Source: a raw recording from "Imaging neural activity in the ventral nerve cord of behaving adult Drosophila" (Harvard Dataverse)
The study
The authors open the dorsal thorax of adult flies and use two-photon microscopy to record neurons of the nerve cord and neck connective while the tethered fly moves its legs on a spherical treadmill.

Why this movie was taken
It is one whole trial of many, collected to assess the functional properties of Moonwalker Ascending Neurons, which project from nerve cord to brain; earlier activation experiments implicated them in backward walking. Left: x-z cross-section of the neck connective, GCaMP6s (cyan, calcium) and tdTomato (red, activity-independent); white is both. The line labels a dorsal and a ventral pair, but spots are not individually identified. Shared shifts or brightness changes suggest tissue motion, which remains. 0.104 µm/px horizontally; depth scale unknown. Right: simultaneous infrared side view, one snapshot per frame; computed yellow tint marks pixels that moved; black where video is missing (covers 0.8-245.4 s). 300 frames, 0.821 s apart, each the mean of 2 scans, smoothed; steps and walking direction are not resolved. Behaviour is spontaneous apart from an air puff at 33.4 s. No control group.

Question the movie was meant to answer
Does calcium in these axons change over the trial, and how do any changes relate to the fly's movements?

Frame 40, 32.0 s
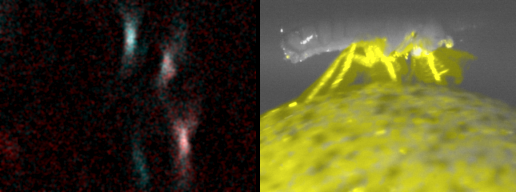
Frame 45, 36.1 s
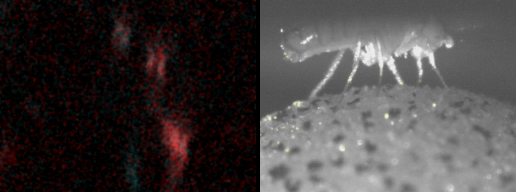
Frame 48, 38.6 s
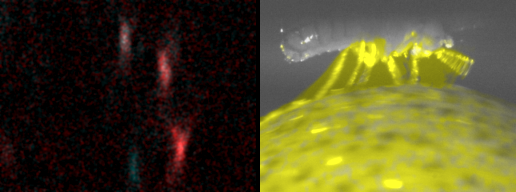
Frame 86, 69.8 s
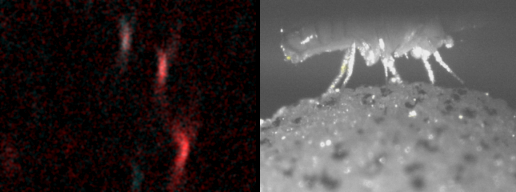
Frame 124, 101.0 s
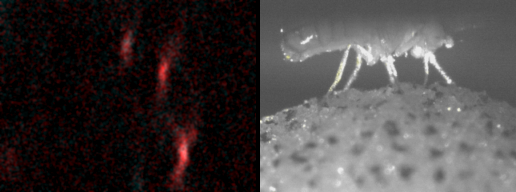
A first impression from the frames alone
Compact and middle axons surge when the whole abdomen tip flexes during leg movement, not with walking as such. Seen: severalfold GCaMP6s gains against steady tdTomato fall within about a frame of abdomen-tip flexion at 25.5, 40.2, 57.5, 78.8, 108.4, 129.7, 165.0, 206.8 and 223.3 s. Walking before these moments leaves both axons low. My earlier measurements gave about 75-80% ratio growth around walking frames with flexion against 6-7% without. The background mentions backward walking but not the abdomen. Inference: the axons may report or help produce pushing or backing, or may carry abdominal motor or sensory signals. Frames 0.8 s apart cannot order the two events.

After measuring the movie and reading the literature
Ascending axons fire when the abdomen jerks
In four of four recordings from three tethered flies, two nerve fibres thought to be the dorsal moonwalker ascending neurons usually light up when the end of the abdomen moves during vigorous leg activity rather than during walking as such; this probably accompanies the leg-pushing act already linked to these cells, but pushing itself could not be measured here.

Missing tests come first. Push force, ball direction and abdomen angle could not be measured from one snapshot per 0.8 s, and no abdomen was immobilised. What follows is association only.

Moonwalker ascending neurons run from the fly's nerve cord to its brain. The first reader claimed that the two upper axon profiles brighten when the abdomen tip flexes, and not with walking as such. The observation holds. All nine listed moments show a 2.0-7.5-fold ratio rise with near-steady red. Across four movies from three flies, 60 of 72 surges had strong abdomen motion within one frame, well above walking-frame rates of 46-54%. In the main movie, walking frames without abdomen motion left the ratio at about 0.95-fold.

Because I had redrawn some abdomen boxes after seeing the data, I chose an abdomen pixel in half of each movie and tested it on the other half. It held in 16 of 16 tests (r=0.50-0.86) and beat the best pixel elsewhere in 15. Counts of held-out surges were too small to be significant in 10 of 16.

The link is neither necessary nor sufficient. Twelve surges lacked abdomen motion, and only 53-65% of abdomen-motion onsets during walking led to a clear rise. At rest, abdomen movement did nothing: 0 of 12 still frames surged, and ventral-tip pulsing was no different from rest.

The authors report that these cells fire when flies extend all six legs and push down, and a later screen adds backward walking. 'Not walking as such' is therefore known. The simplest reading, about 60%, is that abdominal motion belongs to that push, as bracing or passive displacement. One result pulls the other way: abdomen motion improved cross-validated prediction beyond leg and ball appearance in all four movies, by 0.08-0.20, where another pixel added 0.01-0.03. That corrects my earlier, insensitive analysis. Leg tint saturates and gauges force poorly, so this does not prove an abdominal signal.

Could the processing have made this? Averaging two scans splits moving profiles, and red rises up to 1.3-fold. But the ratio rises several-fold, decays over seconds, and the ventral profile in the same scans is far less selective. The motion tint is thresholded and cannot tell flexion from shift. Tint and calcium come from separate cameras.

The nearest paper opened is the source, PMC6197219. What is left as new is the abdominal marker. I found no print report in the passages and searches examined, but figures and supplementary movies were unavailable. The claim covers three tethered, dissected flies only. A decisive test would model ball pitch, leg extension and abdomen angle together at full rate, then immobilise the abdomen.

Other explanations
1. The axons carry an abdominal motor or sensory signal in its own right: about 18%. For: checks. Against: 0 of 12 still frames with abdomen motion surged; ventral-tip motion at rest gave 0.80x (19 frames, main) and 0.77x (4 frames, second trial), no different from rest; 12 of 72 surges had no abdomen motion, including fly 4 frame 266 (2.71x, ball, hind and mid legs still, air-puff period). 
2. Passive displacement of the abdomen by leg force or body pressure: a version of the best reading, inside its 60%; cannot be separated here. 
3. Backward walking with the abdomen incidental: about 14%. Direction unresolved, so not tested; the source reports bimodal anterior-posterior ball rotation with pushing. 
4. General vigour or arousal: about 5%. The ventral profile follows walking more, but vigour was not measured on a true scale. 
5. Tissue-motion artefact in the ratio: about 3%. Red rises up to 1.32x with abdomen motion in the compact profile and profiles split, but ratios rise several-fold, the ventral profile does not follow, and decay lasts seconds. 
The picture of two kinds of abdominal movement is a matter of state, not place: during walking the ventral-tip region correlates too (r=0.60, 0.65; joint weights 0.23/0.23 and 0.39/0.24 for rim/ventral).

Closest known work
Nearest: PMC6197219 (opened, passages), same dataset: dMANs active with six-leg push-down. Same: surges tied to an act distinct from plain walking. New here: abdominal motion marks the surges, and adds prediction beyond leg/ball appearance. 
PMC10076225 (opened, passages): screen including MAN-spGal4; MAN encodes pushing and backward walking, forward walking more weakly and often co-occurring with pushing. Its pose tracking covers the abdomen, but the passages read give no MAN-abdomen link. 
PMC9411199 (opened, passages): connective imaging in an implanted preparation; nothing on MANs and abdomen found. 
PMC12222017 (opened, passages): connectome; describes sexually dimorphic ascending neurons with abdominal-ganglion input, no MAN-abdomen statement found. 
PMC7710706 (not opened, abstract only): moonwalker descending neurons.

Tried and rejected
Large percentile-thresholded abdomen box: failed in fly 4 (AUC 0.33-0.35); the working signal there is a small spot. Box-based 'abdomen adds only 0.02-0.04 in flies 1 and 4': withdrawn after a check. Separation of rim shift from ventral-tip pulsing by location: withdrawn, both correlate in walking. Ball-horizon height as a push measure: SD 8-17 px, unreliable. Lags: correlation is highest at zero to one frame in main, the other fly-2 trial and fly 1, too coarse for order. Whole-tip motion with legs still: 12 frames, 6 under the strict rule. Air puff as cause in main: the first surge (25.5 s) precedes the 33.4 s puff.

